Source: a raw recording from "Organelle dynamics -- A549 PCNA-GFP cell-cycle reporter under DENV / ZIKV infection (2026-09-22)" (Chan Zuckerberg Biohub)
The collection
A549 human lung adenocarcinoma cells, endogenously tagged with PCNA-GFP, were left uninfected or infected with dengue or Zika virus (MOI 5; 70,000 cells seeded per well). They were filmed in 28 fields per condition, to record the cell-cycle reporter and label-free cell structure over time under each condition.

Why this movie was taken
It is one field from the Zika well (C4, MOI 5); uninfected (C2) and dengue (C3) wells are the comparisons. Nobody chose it for what it shows, so it may be uneventful. Left panel: PCNA-GFP fluorescence (white), which marks DNA replication foci in S phase. Right panel: label-free phase of the same field, one plane. No channel reports which cells are infected. There are 91 frames, 30 min apart, from 3 h to 48 h after infection; virus was added before filming. Scale 0.227 µm per pixel. The fluorescence is a projection that may miss part of the cells' depth, reduced in size, with gamma 0.55 and fixed contrast; the brightest parts can saturate. Bleaching, drift and focus are not corrected. Fields of one well can overlap, so they are not independent replicates.

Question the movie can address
How do PCNA-GFP level and pattern, cell division, cell shape and cell survival behave over time in this Zika-exposed field, and does anything differ from the uninfected wells?

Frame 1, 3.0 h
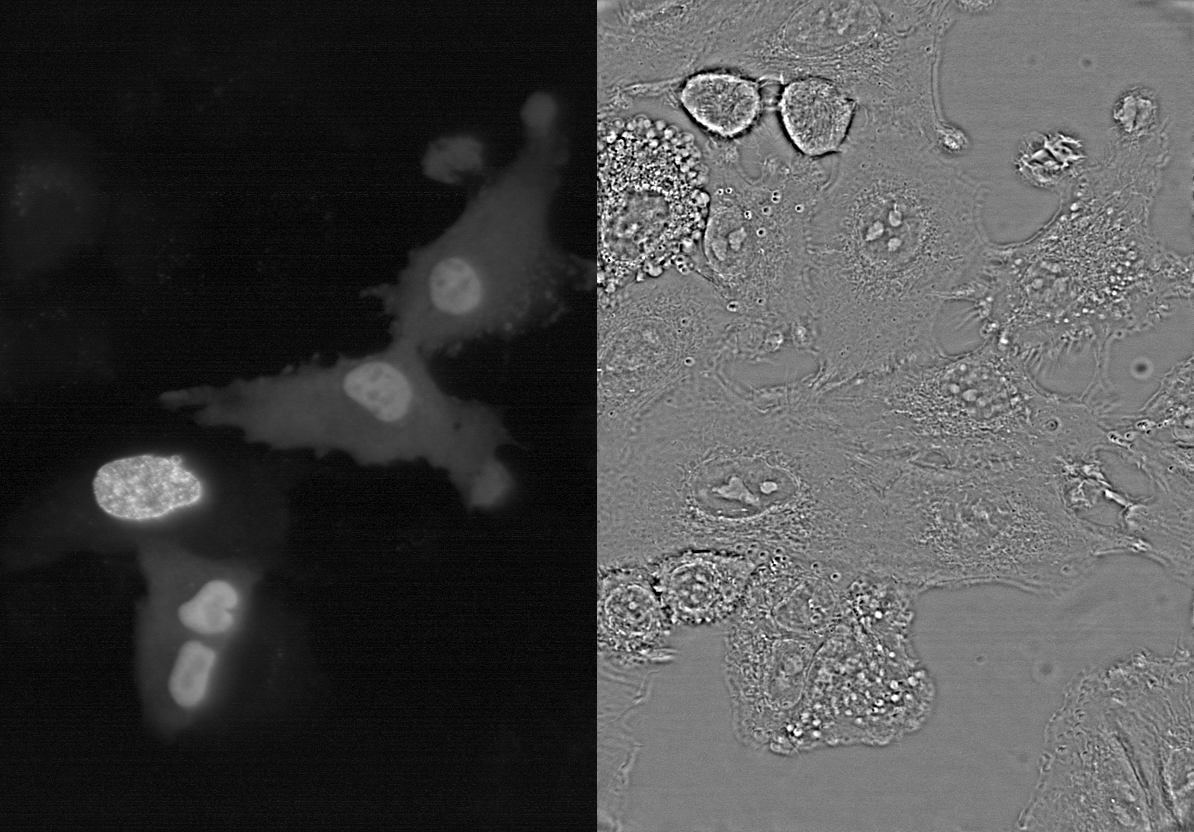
These A549 lung carcinoma cells carry GFP on PCNA, the ring-shaped clamp that holds DNA polymerase on its template. In S phase PCNA concentrates at active replication sites as foci; in G1 and G2 it is mostly diffuse in the nucleus, and it spreads through the cell when the nuclear envelope breaks down in mitosis. Zika virus copies its RNA on remodelled ER membranes in the cytoplasm, so any effect on this nuclear reporter would be indirect, through cell-cycle control, stress or death. The film asks whether replication, division and survival change as infection proceeds.

At 3 h the cells are at different cell-cycle stages. One nucleus is densely filled with PCNA foci, so it is replicating DNA, probably in early to mid S phase. Other labelled nuclei hold smooth PCNA that spares the nucleoli, which fits G1 or G2, and two such nuclei lie close together in what may be a binucleate cell or a pair of daughters. A rounded pair joined by a narrow bridge is finishing cytokinesis, yet shows almost no GFP, as do many spread neighbours, so the reporter covers only some cells. Several cells are already packed with granules or vacuoles; this early, that probably predates any Zika effect.

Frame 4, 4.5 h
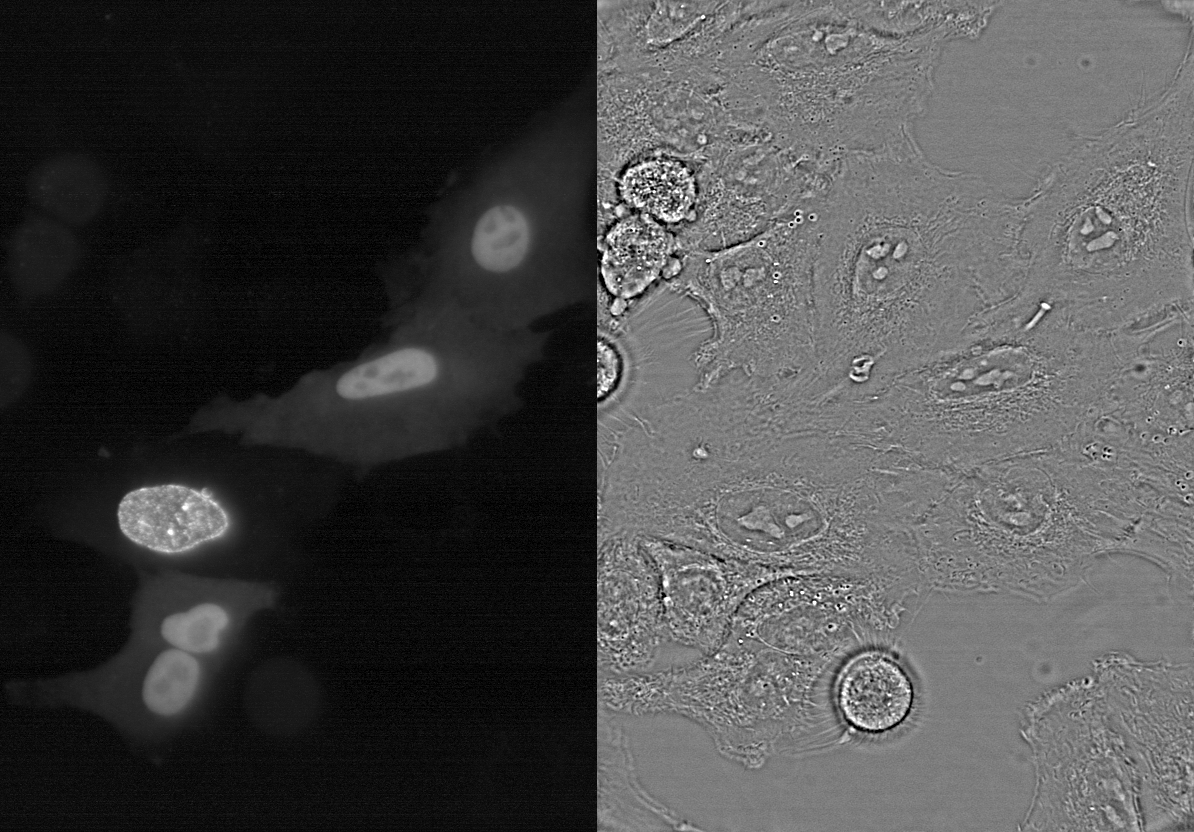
The replicating nucleus is moving through its S-phase programme. At 3 h its PCNA foci were fine and filled the nucleus; by 4.5 h PCNA traces the nuclear rim and a few large foci stand out inside. In other mammalian cells this marks the shift from early-replicating euchromatin to later-replicating heterochromatin, so this cell is probably in mid to mid-late S.

Division also continues. The granule-packed cell near the paired nuclei rounds up between 4.0 and 4.5 h, leaving retraction fibres, with faint PCNA spread throughout, as expected in mitosis. The vacuole-rich cell beside the earlier cytokinetic pair rounds by 4.0 h and is two blebbing round cells by 4.5 h, probably new daughters. The granules therefore did not block mitotic rounding and need not signal dying cells.

The two upper labelled cells flatten, their nuclei enlarge, and their nucleoli become fewer and larger, suggesting early-G1 sisters. Nothing here requires a Zika effect.

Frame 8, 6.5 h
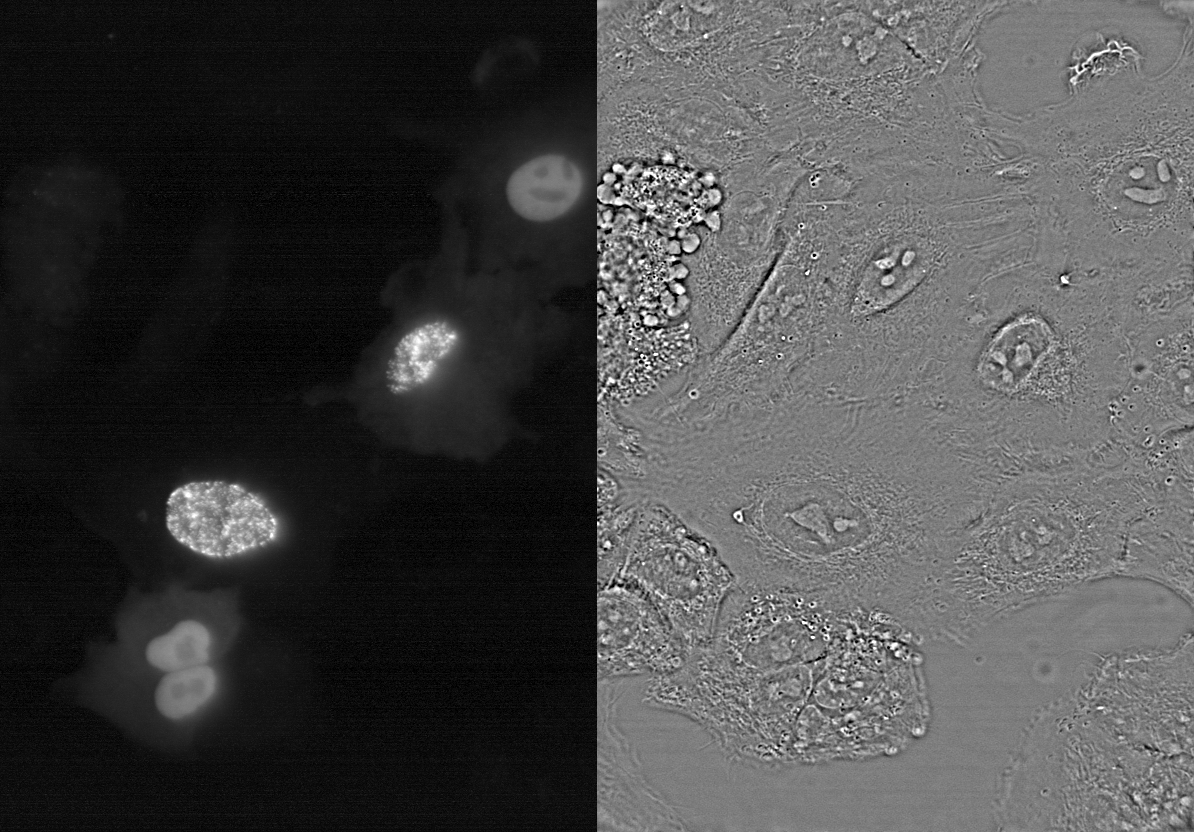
The middle labelled cell enters S phase in this interval. Its PCNA stays smooth through 5.5 h, becomes grainy at 6.0 h and is concentrated in bright, crowded foci by 6.5 h, leaving the nucleoplasm between them dim. Clamps are probably being loaded as many origins fire. Widespread repair foci are possible, but this onset fits G1/S better. The upper nucleus remains smooth, so the "early-G1 sisters" reading now looks doubtful, at least for this cell, which was probably already in late G1.

The nucleus that was already replicating keeps its foci, and its rim breaks into discrete spots, consistent with mid-to-late S. The paired nuclei stay smooth.

The mitotic cell beside them respreads as a blebbing mass by 5.0 h and loses most blebs by 6.5 h, probably having divided between frames. The blebbing group near the earlier pair still carries large blebs; slow post-mitotic spreading or early death remain possible. Replication entry and mitotic exit continue despite virus exposure.

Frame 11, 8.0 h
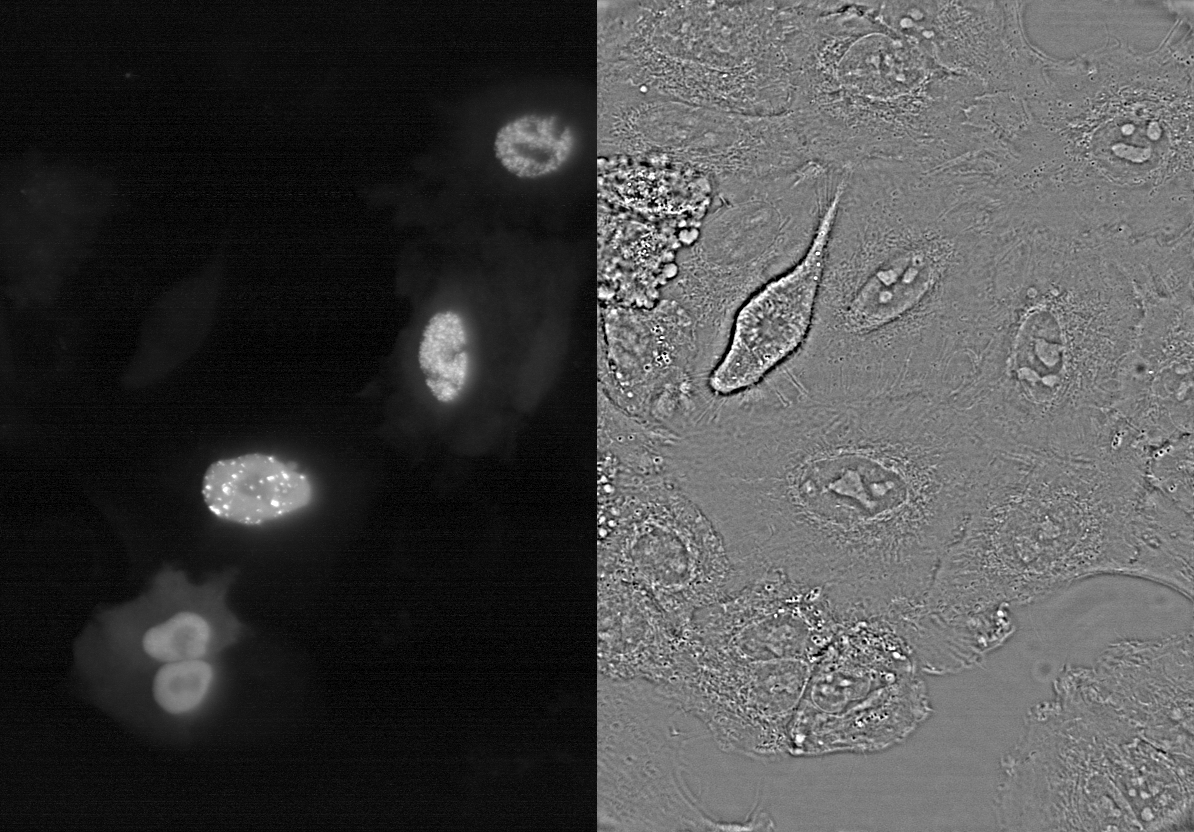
Two labelled cells are now early in replication while another nears its end. The upper nucleus enters S phase between 6.5 and 7.0 h, when its smooth PCNA becomes grainy, then gathers into foci that spare the nucleoli. It starts about an hour after the middle cell, so the two could still be sisters, but in late G1 when first seen. The middle nucleus grows longer and its clumped PCNA evens into a dense, fine texture, probably as early-S origins fire more widely.

The earlier replicator's foci coarsen through 7.5 h; by 8.0 h a few bright spots sit on smooth nucleoplasmic PCNA. Most clamps have probably been unloaded, leaving late-replicating heterochromatin to finish. The rapid clearing argues against a stalled S phase here.

The paired nuclei remain smooth. A faintly labelled spread cell abruptly contracts into a spindle between 7.5 and 8.0 h, with fibres left at its margin. It may be rounding for mitosis, but stress or migratory retraction would also fit.

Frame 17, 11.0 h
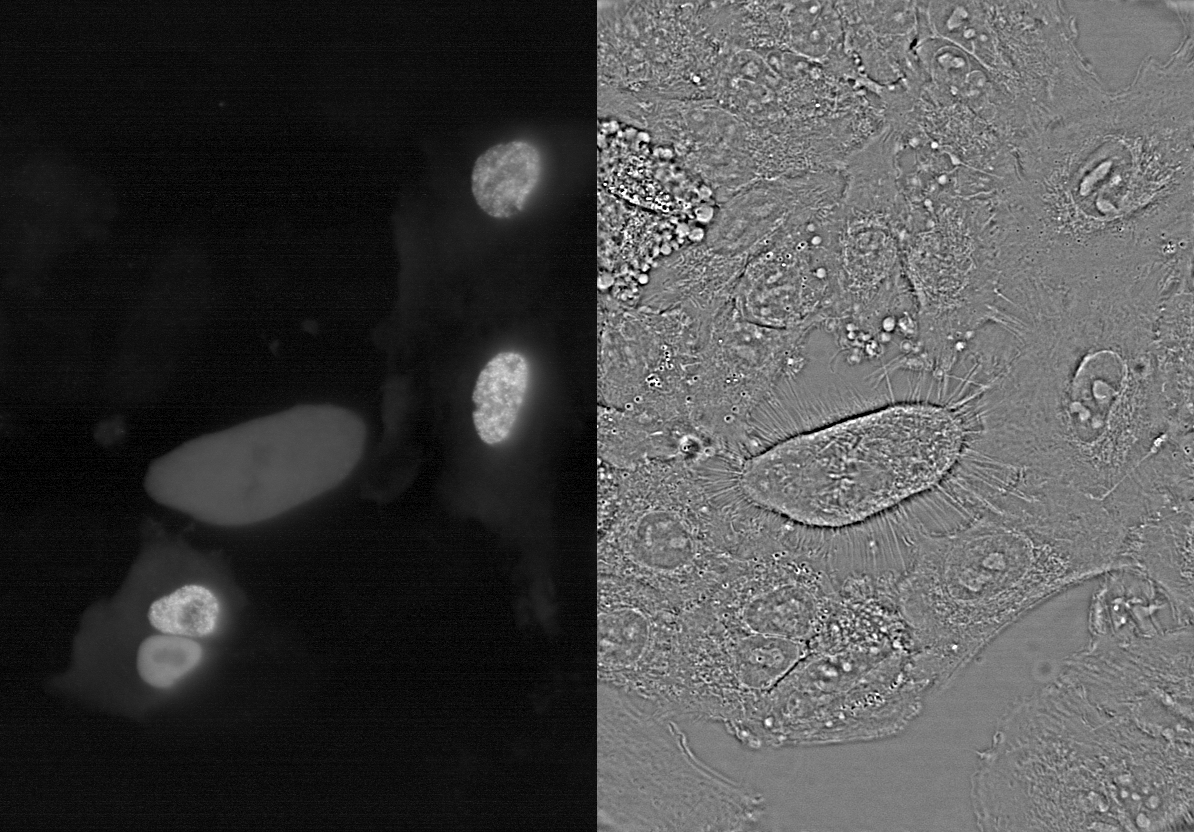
The earlier replicator completes S phase and reaches mitosis, so its chromosomes were copied well enough to pass G2 control. Its late PCNA foci almost vanish by 8.5 h, the last specks are gone by 9.5 h, and its nucleus stays smooth until 10.5 h, giving a G2 of roughly 2 h. By 11.0 h PCNA fills a contracted cell held by retraction fibres: the nuclear envelope has broken down, diluting PCNA rather than destroying it.

The spindle-shaped cell was indeed entering mitosis; it becomes two round daughters by 8.5 h and respreads. Three other weakly labelled or unlabelled cells also contract and apparently divide, so division remains active.

One paired nucleus enters S at 8.5 h, while its partner stays smooth through 11.0 h. Nuclei sharing cytoplasm usually start replication together, so separate daughters now seem likelier than a binucleate cell.

The upper and middle nuclei are still replicating. The vacuole-rich daughters beside the earlier pair are settling rather than dying: they lie flat against each other along a clear boundary, and their fringe of vesicles or blebs resembles the one their mother carried at 3 h, before she divided.

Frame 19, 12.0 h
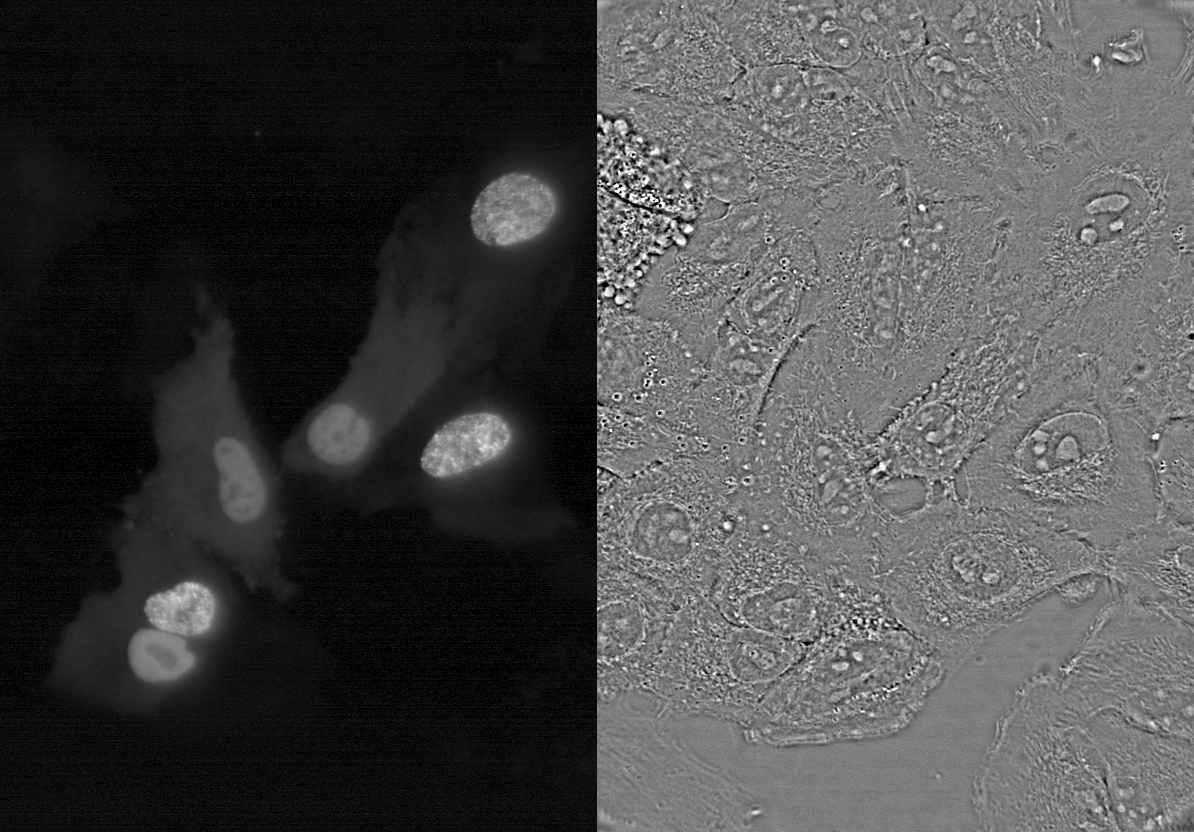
The mitotic cell completes division, and its daughters are rebuilding working nuclei. At 11.0 h a faint band of PCNA exclusion crossed the cell's centre, probably aligned chromosomes. By 11.5 h two blebbing daughters have separated, each with PCNA just beginning to gather in a nucleus. By 12.0 h the blebs are mostly gone, the cells are flat and elongated, and PCNA fills smooth nuclei with several small gaps, probably re-forming nucleoli. This shows resealed envelopes and active import, although much PCNA remains in the cytoplasm. With an intact G2 nucleus at 10.5 h, the cell went from envelope breakdown to two daughters in about an hour or less, with no sign of mitotic delay.

The upper and middle nuclei remain in S phase. The upper one enlarges with a fine pattern, while the middle one has coarser clumps, fitting its earlier start. One paired nucleus still replicates beside its smooth partner. The vacuole-rich daughters keep their fringe of vesicles without collapsing or fragmenting, which fits living cells.

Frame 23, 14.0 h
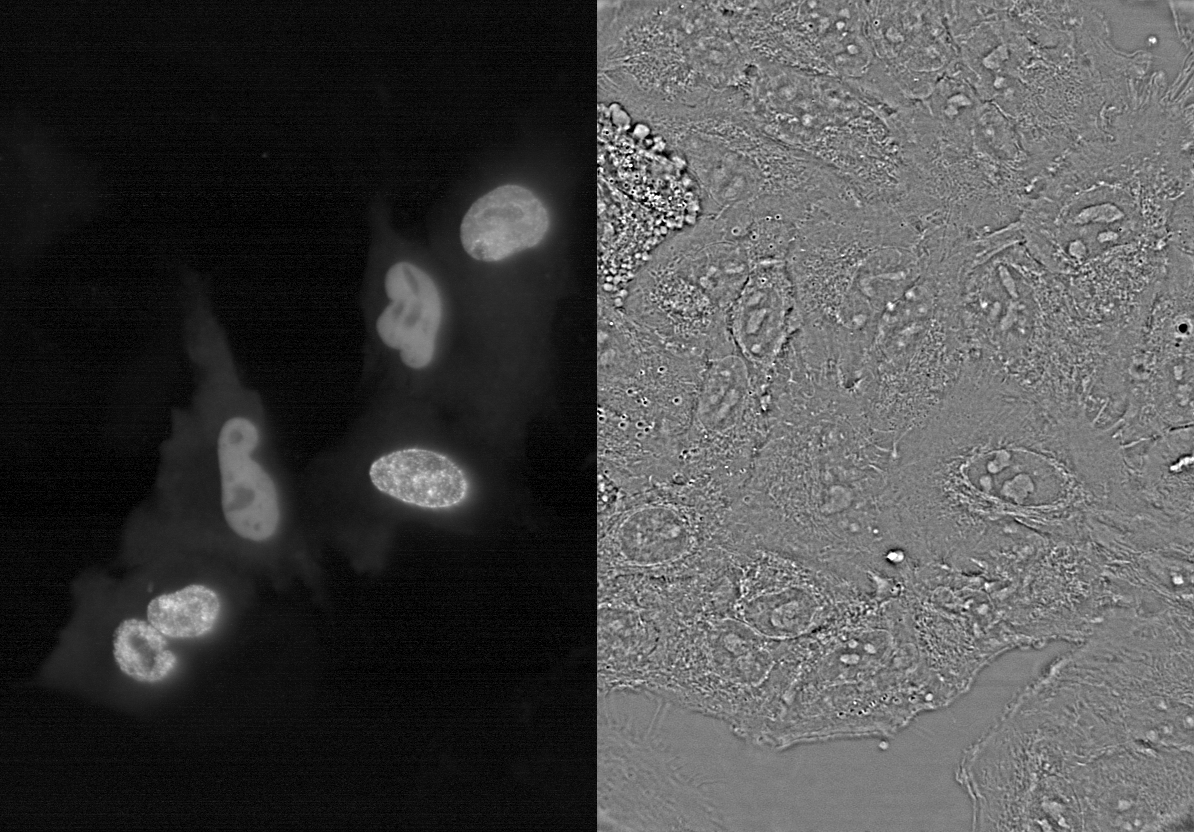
The paired nuclei now both replicate DNA, the second starting about four hours after its partner. Its PCNA is smooth at 12.0 h, grainy by 12.5 h and gathered into crowded foci by 13.0 h around its central gap. This delay further favours separate cells, since nuclei sharing cytoplasm usually respond together to the same S-phase signals.

The new daughters move into G1. Import and nuclear growth raise the nuclear share of PCNA while cytoplasmic signal falls; the nuclei enlarge and indent, and their small gaps give way to fewer, larger ones, probably fused nucleoli. Neither has foci.

The middle nucleus gains a PCNA-marked rim by 14.0 h, fitting mid S after about 7.5 h of replication. The upper nucleus looks smoother, but focus leaves its stage uncertain.

An unlabelled cell beside the gap contracts at 12.5 h and that area is flat again by 13.0 h; rapid division or transient retraction could explain this. The vacuole-rich daughters are lengthening along the sheet and their fringe of vesicles is shrinking, so the suspicion of early death there can be dropped.

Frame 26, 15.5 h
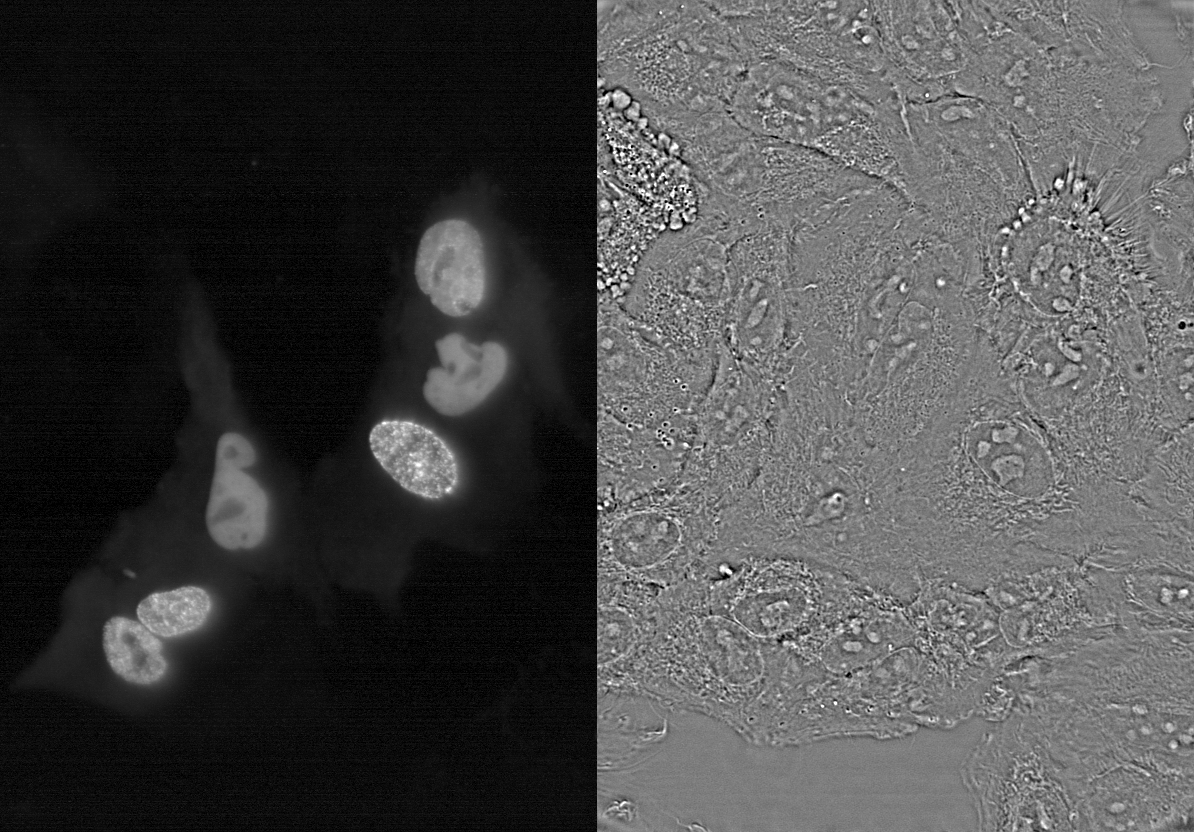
The middle cell moves deeper into its S-phase programme. Its PCNA rim, continuous but thin at 14.0 h, breaks into distinct beads by 15.5 h, and separate interior foci stand out from dimmer nucleoplasm. Replication has probably shifted toward peripheral and perinucleolar heterochromatin, about 9 h after onset, so forks are still advancing.

The upper cell abruptly pulls in its outer margin between 15.0 and 15.5 h, leaving retraction fibres and small blebs, while its nucleus moves toward its labelled neighbours. PCNA remains nuclear, so the envelope is intact and this is not yet mitosis; rear retraction during migration seems likeliest, though stress is possible. Its mottled PCNA leaves its S-phase stage uncertain.

Both recent daughters stay smooth and free of foci, consistent with G1. The upper daughter's nucleus becomes deeply lobed as it moves, probably bent by cytoskeletal forces; lobing alone does not indicate apoptosis. The paired nuclei still replicate, and neighbouring sheets spread into the narrow arm of the gap.

